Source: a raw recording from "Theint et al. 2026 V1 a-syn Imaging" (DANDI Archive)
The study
Lewy body dementias involve alpha-synuclein aggregates in cortical neurons and impaired visual perception. The authors inject primary visual cortex (V1) of Thy1-jRGECO1a mice with alpha-synuclein pre-formed fibrils, which seed aggregates, or a control solution, and image the awake mice through a cranial window over the following months.

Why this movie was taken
It is one of many recordings of spontaneous or visually evoked activity. Mouse 969, awake and head-fixed, 2 months after injection; the file does not say which injection. Two-photon imaging of upper-layer V1. jRGECO1a brightens in neurons and their processes when they fire; it does not report aggregates. Left: fluorescence. Right: rise above baseline (dF/F against each pixel's 30th percentile, 0 to +73%), smoothed; faint flickering grain is photon noise. By protocol, gratings drifting in one of 8 directions were shown to the opposite eye for 1 s, with 3 s of gray between; onsets and directions are not in the file. Excerpt of 59.6 s, 150 frames, 0.4 s apart, each averaging 4 raw frames (10 Hz). Pixels 1.1 µm. Frames rigidly aligned; motion in depth remains, bleaching uncorrected. Orientation may be rotated or mirrored.

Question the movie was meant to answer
Which neurons, if any, change in fluorescence while the mouse views gratings, when, and how strongly?

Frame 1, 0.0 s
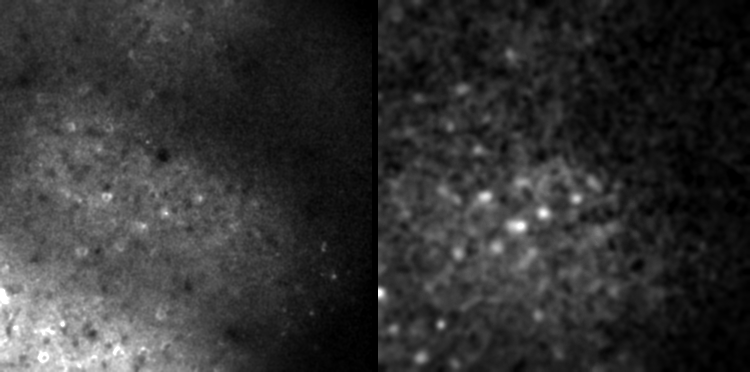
Layer 2/3 of mouse V1 is a sheet of mostly excitatory pyramidal neurons embedded in neuropil, a dense mesh of dendrites and axons. Thy1 drives jRGECO1a in many of the pyramidal cells. Spikes open voltage-gated calcium channels, calcium binds the sensor, and the soma brightens within a fraction of a second. Once firing stops it dims quickly: the half-time was 0.11 to 0.18 s in layer 2/3 of anesthetized Thy1-jRGECO1a mice (PMC6181368), so a cell that stays bright for a second is probably still spiking. In healthy V1, many of these cells prefer one grating orientation or direction, so each stimulus should recruit a different sparse subset. The experiment asks whether that recruitment persists in cortex that may carry seeded alpha-synuclein; the sensor cannot show aggregates, and this mouse's injection is unknown.

The network is already active as the excerpt opens. About half a dozen soma-sized spots in the central labelled patch stand well above their own baselines, with weaker ones around them, while most neighbours stay quiet. Several match somata visible in raw fluorescence, where ring shapes fit sensor filling cytoplasm but not nucleus. The surrounding neuropil is slightly raised, suggesting shared input. This could be a grating response or spontaneous firing; one frame cannot separate them. The dim side's silence is uninformative, because weak expression or a vessel's shadow probably leaves too little signal there.

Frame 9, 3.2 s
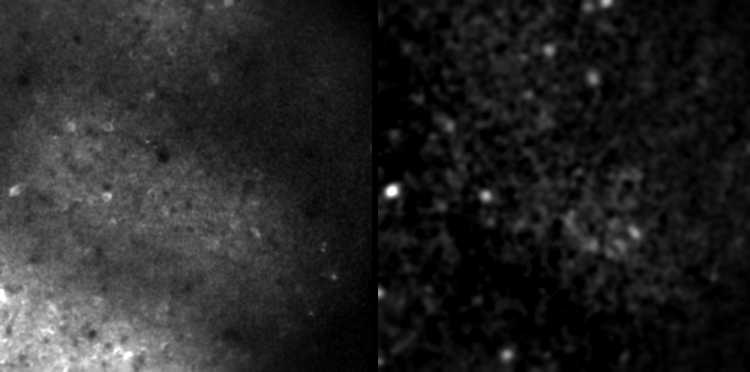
The active ensemble turns over within about a second instead of the same cells firing throughout. Three of the opening somata are still lit at 0.4 s, but the cluster is largely dark by 1.2 s, when other pyramidal cells take over, at the patch's far margin and the field's edge. One margin cell stays raised to 3.2 s, so it probably keeps spiking, since calcium from a single burst should have cleared.

At 2.0 s neuropil brightens almost everywhere by about 16% within 0.4 s, with scattered somata, and has mostly subsided by 2.8 s. The tissue stays in register, so movement in depth is an unlikely cause and shared synaptic drive is probable. A grating onset would supply it, because V1 neuropil answers drifting gratings more reliably than single somata do in other work (PMC5519560). One such rise cannot exclude a fluctuation in arousal. If this is an onset, the opening activity 2 s earlier belongs to another part of the 4 s cycle.

By 3.2 s one opening cell has relit, and an edge cell first lit at 1.6 s brightens again after dimming. A soma bordering the dim region also lights, so strong activity is detectable there.

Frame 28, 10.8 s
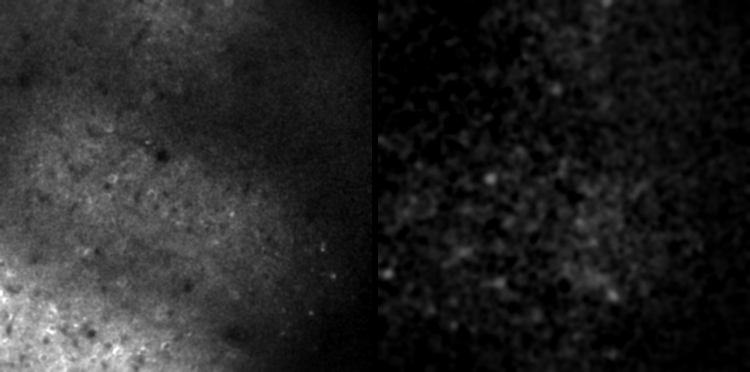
A population response like the one at 2.0 s returns 4 s later, and separate pyramidal ensembles fire around it. At 4.4 s a new group within the labelled patch lights as the brightest edge cell fades; most cells are quiet by 5.2 s, except one near the field's corner. Neuropil then climbs across almost the whole field to a peak at 6.0 s. A soma at the lower margin, weakly raised at 2.4 s, roughly doubles its fluorescence and holds near the map's top from 6.0 to 6.8 s, and another soma joins it at 6.4 s. Shared drive with a few strongly spiking cells, on a 4 s interval, is what a grating onset should produce.

At 7.2 s nearly the whole field falls about 13% below its usual level. The tissue stays sharp and in register, so loss of shared drive is more likely than depth motion; a change in blood volume could add to it.

At 8.4 s a cluster of somata at the patch's upper margin brightens while neuropil rises broadly. This too fades by 9.6 s, leaving a few different cells. No clear field-wide rise marks 10.0 s, the next beat, so a 4 s rhythm is not yet secure. By 10.8 s one soma beside the earlier central cell is active.

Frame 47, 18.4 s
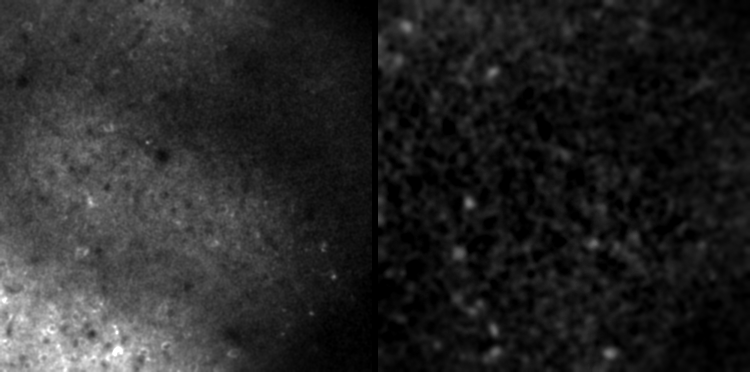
Pyramidal responses now recur at multiples of 4 s, and the strongest group so far fires just after one of them. By 12.0 s four somata strung across the labelled patch light up. At 13.2 s a different soma reaches the top of the map; only a trace remains at 14.4 s, as expected if a short burst ended and calcium was pumped out.

At 14.0 s neuropil rises abruptly over the field, 8 s after the 6.0 s peak and 12 s after that at 2.0 s. The lower-margin cell that led at 6.0 s fires again from 14.0 to 14.8 s and is nearly quiet by 15.6 s. These repeats favour a response to the gratings.

At 15.2 s about nine somata fire together, several at the map's top. They include the edge cell that was bright at 3.2 s, 12 s before, and a close pair at the patch's far margin that is still lit at 15.6 s. The group begins about 1.2 s after the neuropil rise, so it may answer a late phase or the end of a 1 s grating, which is a guess.

At 16.0 s the most central cell of the 12.0 s group brightens again over quiet neuropil, which argues for spiking in single cells. At 18.0 s a smaller field-wide rise falls on the same beat, and by 18.4 s only moderate, scattered cells remain.

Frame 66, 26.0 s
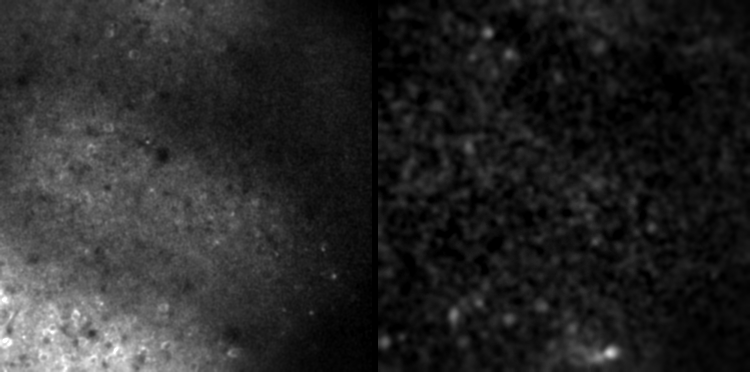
Population activity now swings more widely, and its timing fits the grating cycle better than before. At 19.6 s nearly the whole field lies below baseline; by 20.8 s the neuropil rises broadly with moderately active somata. A second dip and rise follow at 23.2 and 24.4 s, and a pyramidal cell in the upper patch lights at both 20.8 and 24.8 s. The two lows come 1.2 to 1.6 s after the 18.0 and 22.0 s beats, just as the 7.2 s low followed the 6.0 s rise. The tissue stays in register throughout, so depth motion is an unlikely cause and shared drive a likely one.

Within these swings, different cells fire. A neighbour of that repeating cell dominates from 22.0 to 22.4 s. About seven somata stand out at 23.6 s while neuropil is low, which suggests cell-specific spiking, and from 24.8 to 25.2 s up to three others near or reach the map's top. By 26.0 s these have faded as calcium clears.

The lower-margin cell, which fired at 6.0 and 14.0 s and weakly at 18.0 to 18.4 s, is bright again at 26.0 s. A cell that fires repeatedly, each time on the same phase of a 4 s cycle, is good evidence for visual driving, and its changing strength would suit tuning to direction.

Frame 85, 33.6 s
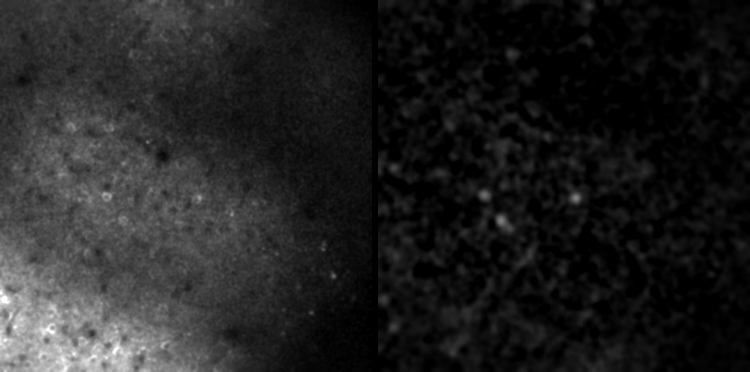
The pyramidal network produces another strong coactivation, an ensemble event rather than a field-wide rise, and its members have fired together before. At 31.2 s about seven or eight somata spread across the labelled patch light strongly, three or four reaching or nearing the map's top, while most neuropil sits at or below baseline. Seven of them, including the edge cell, a central cell and the far-margin pair, also fired at 15.2 s, exactly four grating cycles earlier. The same subset at the same phase suggests a shared stimulus preference. By 32.4 s nearly all have dimmed, as expected after a short burst, and a cell at the field's edge dominates.

One ring-shaped soma in the central patch is lit at 28.4, 31.2 and 33.6 s but not at 32.4 s, so it joins successive groups; two others accompany it weakly at 33.6 s.

Neuropil drops again at 27.2 s, when only about four somata stay raised, rises broadly by 29.2 s, and drops at 30.8 s. With 19.6 and 23.2 s, these lows fall roughly 4 s apart while the tissue stays in register. This strengthens the case for grating entrainment, although the onsets themselves are not recorded.

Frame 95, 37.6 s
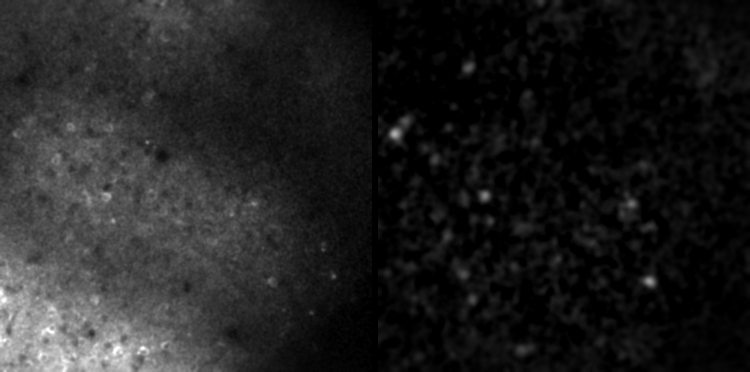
The pyramidal network goes through another response, low and recovery, and its most responsive central cell gives a strong burst. At 34.0 s neuropil rises over the field, again on the 4 s beat, as an upper-patch soma brightens. By 34.4 s the three somata lit at 33.6 s have dimmed and a different cell near the patch's lower margin takes over. It stays lit at 34.8 s as neuropil sinks below baseline, and by 35.6 s only about four somata are raised.

At 36.4 s the neuropil recovers, mostly on the labelled side, with half a dozen somata. The ring-shaped central cell and a close neighbour rise together; by 36.8 s the neighbour has faded while the central cell reaches the map's top, roughly doubling its fluorescence. This divergence argues for cell-specific spiking rather than depth motion. By 37.6 s the central cell has dimmed, as calcium clearance predicts, and other cells, including one at the field's edge, are active.

The low again falls about 4 s after the last, so grating entrainment gains support. The central cell's burst at 36.8 s comes at a different phase from its firing at 31.2 s, so part of its activity is probably spontaneous.

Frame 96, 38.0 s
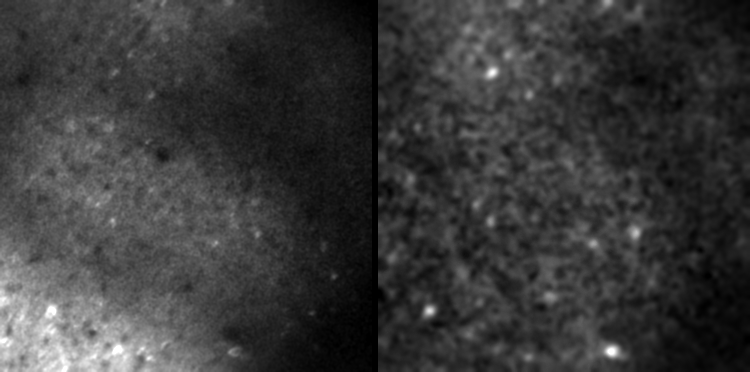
The V1 network responds abruptly on the 4 s beat, while a brief movement of the tissue blurs part of the picture. Neuropil rises across most of the field by about 17% within 0.4 s, as it did at 2.0, 6.0, 14.0, 18.0 and 34.0 s, all separated by multiples of 4 s. Shared synaptic drive at a grating onset is therefore the likeliest main cause.

The active somata of 37.6 s, including the central cell and one near the field's edge, give way to others. The lower-margin pyramidal cell lights at the same phase as at 6.0, 14.0 and 26.0 s. A soma in the upper patch, which has brightened at nearly every beat so far, now roughly doubles its fluorescence. Their timing makes spiking in both more likely than a chance change of plane.

In raw fluorescence, however, fine structure is slightly smeared and several ring-shaped somata fade from view, including some that were hardly above baseline, so calcium clearance cannot explain their loss. The mouse may have flinched or started to move. The strength of this response, and the new spot in the bright corner, could be exaggerated by the shift.

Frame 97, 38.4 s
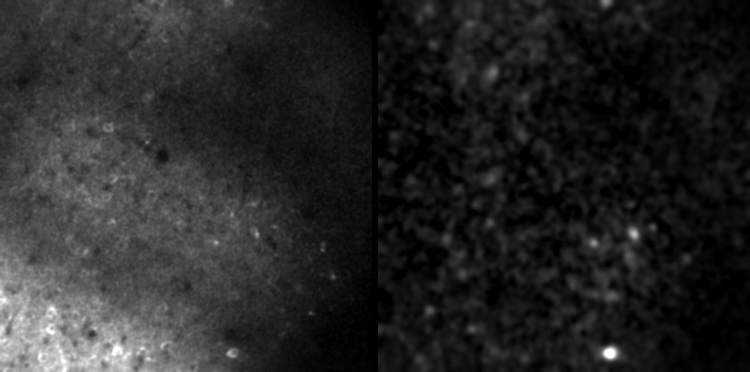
The population response ends within 0.4 s, leaving a few cells that are still spiking. Neuropil falls back to about baseline. Such a fall is within the sensor's reach, since its half-decay in these mice is under 0.2 s (PMC6181368), so it need not mean that the rise was false. Ring-shaped somata, faint or lost at 38.0 s, are crisp again in raw fluorescence, so the brief movement has also ended and probably took part of the rise with it.

The bright-corner soma changes from a filled spot to a ring as its signal nearly vanishes. That fits a section moving from the cell's sensor-filled cap to its nucleus, so its brightening was probably displacement. The upper-patch cell also dims sharply, as it has done after earlier beats, which fits a short response to grating onset.

The lower-margin pyramidal cell instead brightens to the map's top, with its fluorescence more than doubled, while its surroundings darken. It behaved the same way at 6.0 to 6.8 and 14.0 to 14.8 s, so it probably spikes through much of a grating's 1 s. Two somata at the patch's far margin also stay raised, so they were probably active too.

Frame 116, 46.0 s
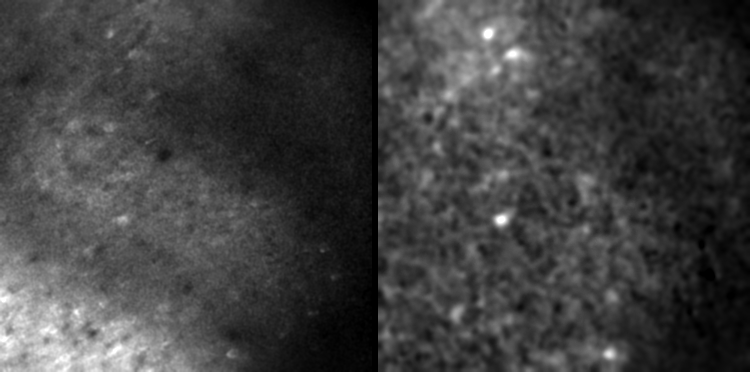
The pyramidal network goes nearly silent, fires a sparse, strong group, and then gives another response on the 4 s beat while the tissue is moving. From 39.2 to 40.4 s almost the whole field lies below baseline, deepest at 39.2 s, yet ring-shaped somata remain sharp in raw fluorescence, so reduced shared drive is more plausible than a depth shift. The low follows the 38.0 s rise by 1.2 s, as after earlier beats. The neuropil recovers by 40.8 s, with a few weakly active cells.

At 43.6 s much of the neuropil is low again, but two somata, one central and one at the field's edge, reach or near the map's top; the central one is a crisp ring in raw fluorescence. Both also fired at 31.2 s, three cycles earlier, so this is good evidence for spiking and for a repeated response.

From 44.4 to 46.0 s somata look smeared and many rings are lost. Neuropil and two somata in the upper part of the field brighten strongly, and at 46.0 s the whole field rises. The mouse may be moving; running boosts V1 responses in other studies (PMC3661981), so activity and displacement are mixed. The 46.0 s rise nevertheless falls exactly on the 4 s beat, and the lower-margin cell returns with it, so a visual response is probably part of it.

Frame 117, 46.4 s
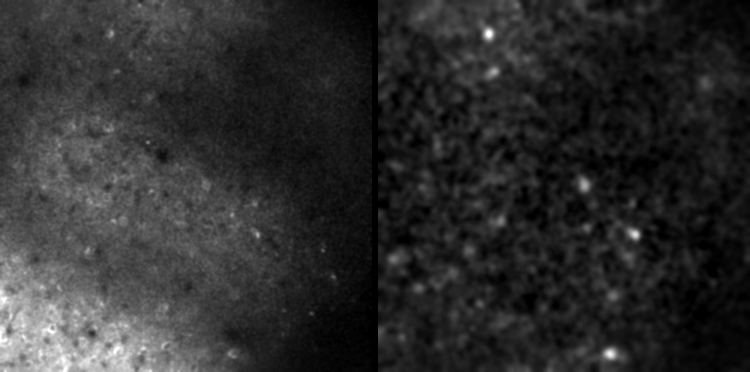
The movement stops and the population response fades together, leaving a few pyramidal cells lit. Ring-shaped somata sharpen again in raw fluorescence as neuropil falls to near baseline within 0.4 s. Sensor decay alone could account for much of that speed, so displacement probably enlarged the 46.0 s rise without creating all of it; the rise kept the timing of earlier responses taken in still tissue.

The central soma bright at 46.0 s turns from a filled spot into a ring and is now only faintly raised. Its sensor-filled cap may have passed through the plane, although it was also weakly active at 33.6 to 34.0 s, at nearly the same phase of the cycle. A bright soma in the upper patch also vanishes, and either cause could explain it.

Two other pyramidal cells outlast the shift. One lies near the field's upper edge. The other is the lower-margin cell, which holds its signal as it did at 38.4 s, so it is spiking again on the same beat. Two somata along the patch's far margin now stand out over quiet neuropil, so they are probably firing too, although a small residual depth offset could contribute. The recurring timing points to gratings, while the movement leaves a locomotion effect possible.

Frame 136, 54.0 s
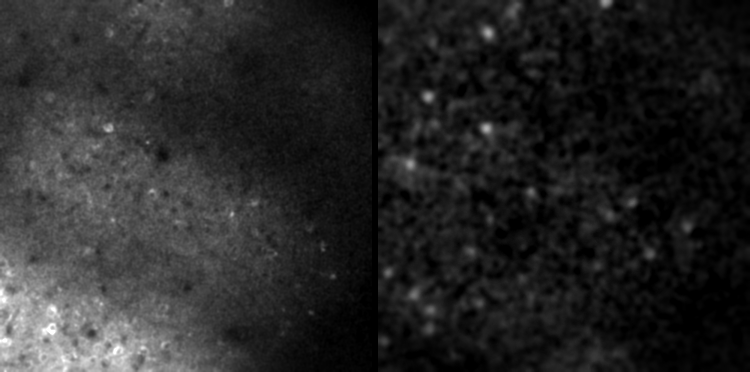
The pyramidal network passes through its two deepest lows since the movement, exactly one grating cycle apart, and then fires sparsely. From 47.2 to 47.6 s neuropil and somata across nearly the whole field fall below baseline. Fine structure in raw fluorescence is as well matched to the rest of the excerpt as at any time, so depth motion is unlikely and loss of shared drive after the response is plausible.

By 48.8 s neuropil rises broadly and two bright-corner somata reach the map's top. A smaller rise at 50.0 s falls on the 4 s beat. Both bright somata have faded by 50.4 s, when a neighbouring cell is moderately raised as neuropil sinks again. At 51.2 s almost every cell and patch of neuropil is below baseline, the deepest low yet, 1.2 s after the beat and 4 s after the low at 47.2 s.

Neuropil recovers by 52.8 s and dips at 53.6 s. At 54.0 s, again on the beat, about ten somata stand out. A crisp ring at the patch's upper margin also fired at 22.0 and 34.0 s, and the upper-edge cell active at 46.4 s is lit again. Cells that return at multiples of 4 s support grating entrainment, though each cell's preferred direction remains unknown.

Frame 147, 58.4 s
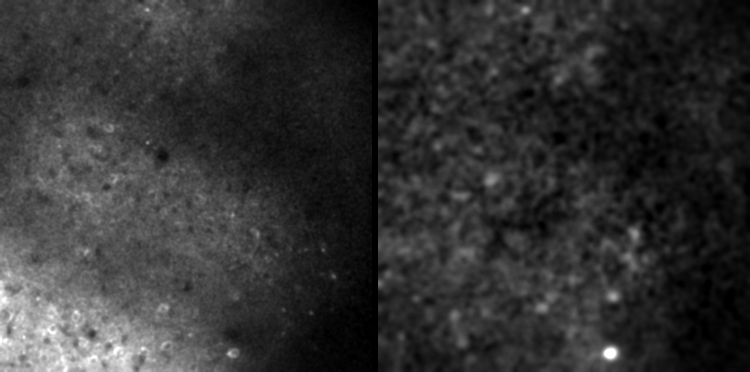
The pyramidal network fires a familiar strong ensemble, quiets, then gives another abrupt response on the 4 s beat. At 54.8 s a bright-corner soma and one in the far part of the patch light up, the latter within raised local neuropil. From 55.2 to 55.6 s about ten or more somata are active, several near the map's top, and a central one is a crisp ring whose fluorescence more than doubles. Much of the neuropil near it stays low, favouring cell-specific spiking. Six of these cells fired together at both 15.2 and 31.2 s, ten and six cycles earlier, which suggests that the same grating, or one with the same orientation, was shown each time. The central ring remains visible but much dimmer at 56.0 s, while two edge somata outlast it, so the cells' firing probably ended at different times.

Most of the field is slightly below baseline at 57.6 s. At 58.0 s neuropil rises broadly by about 19% within one frame and stays up at 58.4 s. The lower-margin ring goes with it to the map's top. The tissue keeps its register and sharpness, so this is probably synaptic drive and spiking rather than displacement. It comes 12 s after the 46.0 s response and 20 s after that at 38.0 s, as a grating onset would predict.

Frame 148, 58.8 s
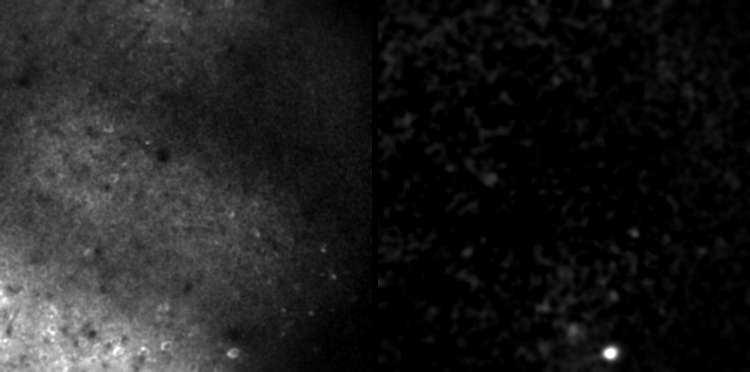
The field-wide response that began at 58.0 s ends within 0.4 s, leaving one pyramidal cell strongly lit. Neuropil falls to or below baseline almost everywhere. The sensor's half-decay of under 0.2 s in these mice (PMC6181368) allows so quick a fall once shared drive stops, and the tissue stays in register, so displacement need not be invoked. The moderately raised somata fade with it, and a central one stays only slightly above baseline, so much of their signal may have been the response of neuropil around them.

The lower-margin cell holds at the map's top and remains a clear ring in raw fluorescence, with its fluorescence more than doubled. It outlasted the neuropil in the same way at 6.8, 14.8, 38.4 and 46.8 s. Its firing therefore tends to last nearly the length of a 1 s grating, whereas the neuropil response is shorter, perhaps because inhibition cuts it off. A weak signal beside it is too faint to count as firing. The recurring phase ties this cell to the stimulus cycle, but without directions its tuning cannot be read.

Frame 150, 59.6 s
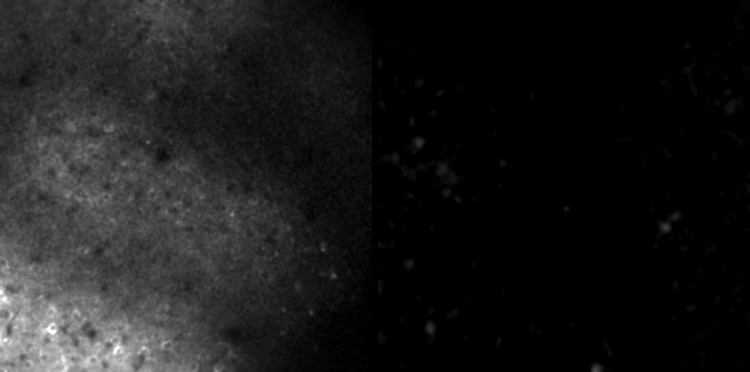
The pyramidal network ends the excerpt nearly silent, and its one strongly lit cell fades within 0.8 s. The lower-margin soma falls from the map's top to moderate by 59.2 s and to baseline by 59.6 s, when its ring is also gone from raw fluorescence. With a half-decay under 0.2 s, calcium clearance after the last spikes is enough to explain this; the cell fell just as fast at 7.2 s, and the tissue remains in register.

Neuropil lies below baseline almost everywhere at 59.2 and 59.6 s, most probably because shared drive has dropped. Only a few somata rise modestly at 59.2 s. One in the patch's upper part persists to 59.6 s, when a bright-corner ring and a cell at the lower edge are also weakly active.

The low at 59.2 s follows the 58.0 s beat by 1.2 s and comes 8 s after that at 51.2 s and 12 s after that at 47.2 s, as the grating cycle predicts. Over the excerpt the population has followed a 4 s rhythm, with individual cells joining on some cycles and not others. That supports visual driving, although missing onsets and directions prevent any tuning from being measured.

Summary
In layer 2/3 of V1, shared synaptic input reaches many pyramidal cells, but only those that spike admit enough calcium to brighten jRGECO1a strongly. Here the whole population followed a 4.0 s rhythm, the protocol's grating cycle. Neuropil rose abruptly, often within 0.4 s, at 2.0, 6.0, 14.0, 18.0, 38.0, 46.0 and 58.0 s, with weaker rises at several other beats, and usually sank below baseline about 1.2 s later. The 4 s cycle explains about 40% of the variance in field brightness; periods of 2.8 to 5.6 s other than 4 s explain almost none. Spontaneous activity in another mouse shows no such rhythm.

Within each cycle, small groups of cells fired and faded within about a second. The tissue clearly moved only from 44.4 to 46.0 s and slightly at 38.0 s, so those amplitudes are less certain. Whether alpha-synuclein shaped any of this cannot be judged without the injection identity or a comparison animal.

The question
Largely yes for which cells, when and how strongly; no for direction. About 100 of 355 soma-sized spots were locked to the 4 s cycle, against 6 of 500 in the spontaneous recording. An upper-patch cell brightened on nearly all 15 beats and hardly at other phases. The lower-margin cell fired on 11 of 15, most strongly at 6.0, 14.0, 38.0 and 58.0 s, with fluorescence up by about 80 to 130%. A separate group fired about 1.2 s later in the cycle, at 15.2, 31.2 and 55.2 s, and partly at 3.2 and 43.2 to 43.6 s. Its strongest cells rose by about 100 to 160%, above the map's +73% ceiling. Neuropil rose by up to about 19% within one frame.

The gratings are the likeliest cause, but their onsets are inferred from the rhythm, not recorded, and directions are missing, so tuning cannot be measured.

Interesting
1. The same cells fired together at 15.2, 31.2 and 55.2 s, with patterns correlated at 0.62 to 0.70, and mostly not on other cycles. They may share a preferred orientation. Confidence is moderate; only three full repeats were seen. Align responses to the stimulus log.

2. Cells have two preferred times, about 1.2 s apart, close to the grating's 1 s. The first may be onset and the second offset or late drift. This is a guess. Record stimulus timing and vary grating duration.

3. Neuropil undershoots after most beats while structure stays in register. Inhibition, loss of spontaneous drive or a blood-volume change could cause it. Image a calcium-insensitive label and track running and pupil.

4. Small puncta in the dim region persist throughout in raw fluorescence. They could be lysosomal sensor, which accumulates in these mouse lines (PMC6181368) and co-localized with LAMP-1 in other jRGECO1a work (PMC4846379), or cross-cut processes. Their identity is a guess. Test with spectral imaging, LAMP1 and phospho-synuclein staining, comparing fibril- and control-injected mice.

